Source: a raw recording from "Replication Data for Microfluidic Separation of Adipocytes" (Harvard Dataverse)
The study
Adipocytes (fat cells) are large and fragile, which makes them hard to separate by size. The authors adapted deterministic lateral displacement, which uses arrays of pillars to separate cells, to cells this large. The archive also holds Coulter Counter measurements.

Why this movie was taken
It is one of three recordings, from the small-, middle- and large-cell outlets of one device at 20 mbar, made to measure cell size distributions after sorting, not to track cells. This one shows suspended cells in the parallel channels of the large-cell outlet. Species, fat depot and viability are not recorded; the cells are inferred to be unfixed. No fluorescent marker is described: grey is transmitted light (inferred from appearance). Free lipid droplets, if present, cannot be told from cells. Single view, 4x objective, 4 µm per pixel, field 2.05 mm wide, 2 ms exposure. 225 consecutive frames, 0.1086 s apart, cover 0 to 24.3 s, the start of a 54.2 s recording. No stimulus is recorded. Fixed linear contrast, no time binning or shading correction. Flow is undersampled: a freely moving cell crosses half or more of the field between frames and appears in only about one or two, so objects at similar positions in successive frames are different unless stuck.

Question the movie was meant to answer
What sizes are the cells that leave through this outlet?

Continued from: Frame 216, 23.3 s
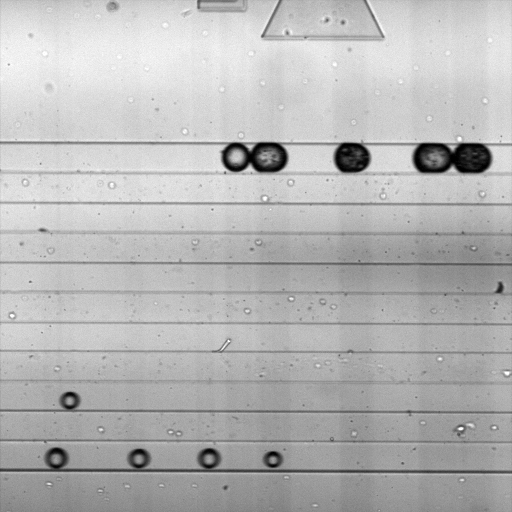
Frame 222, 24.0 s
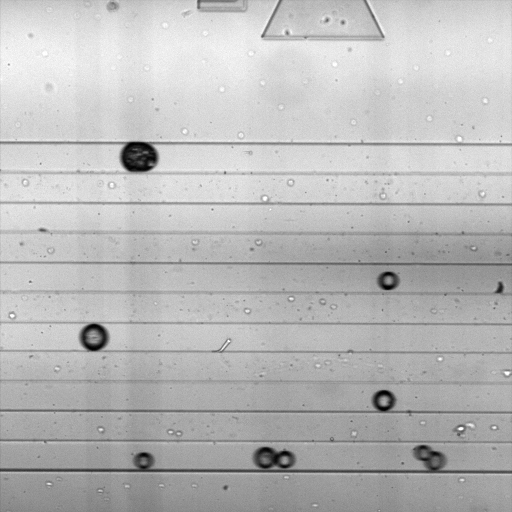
The outlet has briefly run empty and refilled without the flow stopping: at 23.8 s no whole body remained in any channel, yet bodies matched before and after the gap mostly travelled at about 12 to 13 mm/s. Numbers in the six channels rise and fall almost independently of one another, so a chance gap explains this at least as well as a shared interruption in loading upstream. The last first-channel pair kept its notch and roughly 130 µm spacing for another 0.85 mm, again at 7.8 mm/s. This strengthens the case for adhesion or fluid coupling.

Nine bodies, probably adipocytes, are now visible. A lone mottled one fills the first channel, about 155 µm long, but a ringed body about 110 µm wide occupies the fourth, so any steering of large bodies is incomplete. The sixth spans about 65 to 90 µm and carries two close pairs; overlapping grey outlines in the leading pair suggest different heights, though contact is possible.

A small body beside the fourth-channel fibre at 23.5 s was gone by 23.6 s, so it was not captured.

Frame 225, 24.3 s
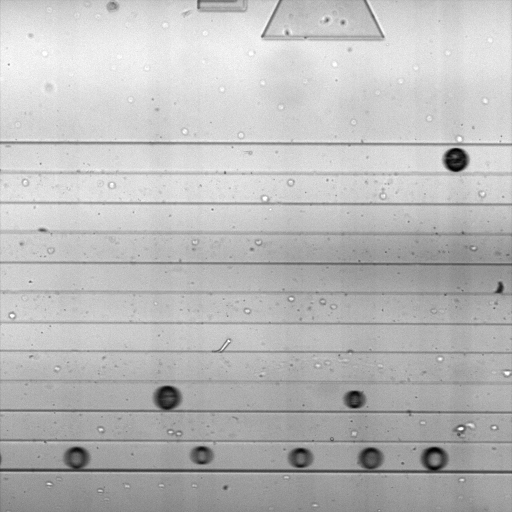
The flow through several channels probably quickened briefly at the end of this interval. From 24.1 to 24.2 s, likely matched bodies, probably adipocytes, travel at 12.5 to 12.8 mm/s in the fifth channel and 12.3 in the sixth. By 24.3 s, a body in the fifth has left, requiring about 14, and the likeliest match in the sixth needs about 15.5. Most bodies now look greyer and slightly more stretched, as faster motion during exposure would produce, so the earlier notes relied too heavily on height to explain greyness. A pressure fluctuation or less blockage downstream could be responsible.

In the fifth channel, a body about 100 µm wide slowly gained on a 70 µm one, so size alone still does not set speed. The first channel delivered two more wall-wide bodies, then one about 95 µm wide, while the sixth carries bodies of about 75 to 90 µm. Their ranges meet, so any steering by size is incomplete.

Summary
White adipocytes typically store triglyceride in one large droplet inside a thin rim of cytoplasm, which makes them buoyant, soft and fragile. The pillar array, outside this view, should displace the largest ones into this outlet. From 0.0 s the channels carry round bodies, probably adipocytes, whose dark rims and clear centres fit a single refracting lipid core. Most travel singly. From 0.2 s some fill their channels with flattened sides, as soft, lipid-filled bodies squeezed by the walls would; the longest plug (9.4–9.5 s) passed without jamming. About 11 bodies are in view during the first 12 s and about 8 later. The swings between frames, from about 20 (3.5 and 5.2 s) to none (23.8 s), are little larger than random arrival would give. Bodies mostly move at 10–14 mm/s; wall-wide ones tend to be slower, and smaller ones sometimes queue behind them, but below wall width size hardly affects speed. Wall-wide bodies came mainly through the first channel, throughout the recording. No rupture or merging was seen, though viability cannot be judged.

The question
The movie answers it largely for these 24 s. Single-looking bodies in all frames have a median width of about 80 µm, and nine in ten are about 70–115 µm; about one in nine is 100 µm or wider. A large tail fills the 120 µm channels, often 145–180 µm long (0.2, 16.4, 23.0 s); the longest single bodies equal spheres of roughly 135–145 µm if round in section. A 225 µm plug (9.4 s) may be one body or several. Some bodies are only 55–65 µm (17.4 s), and a few are about 20–30 µm (14.3–16.4, 22.3–22.6 s). Measured the same way, bodies of at least 40 µm have medians of about 67 µm at the middle outlet and 53 µm at the small outlet, where none reaches 100 µm, so the device does sort by size, with overlap. Confinement, blur, clumps, repeat counts and oil droplets bias these widths, and without the unsorted input and the flow through each outlet, efficiency cannot be judged.

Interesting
1. Large bodies pressed together keep their boundaries (21.4–21.6, 21.9–22.0, 23.2–23.4 s). Intact membranes could prevent merging, but surface-coated oil might too. I am confident no merging is visible, but not of the cause. Membrane and nuclear dyes, with a free-oil control, would separate cells from drops.

2. Small bodies sometimes arrive in compact clumps (9.7, 17.4 s; the second still packed after 1.6 mm), and ragged aggregates carry strands (4.7, 14.8–14.9 s). Residual matrix may hold adipocytes together, letting clumps sort as large particles. Confidence is moderate for clumping, low for matrix. Collagen staining, further digestion and imaging inside the pillar array would test this.

3. Bodies of similar width can be clear-centred or mottled (6.7 s), and some keep their texture while moving (23.2–23.3 s). They could differ in number of lipid droplets, surface material or damage. Confidence is low, because height, focus and blur also change appearance. Neutral-lipid and viability dyes with confocal imaging of stationary cells would test this.

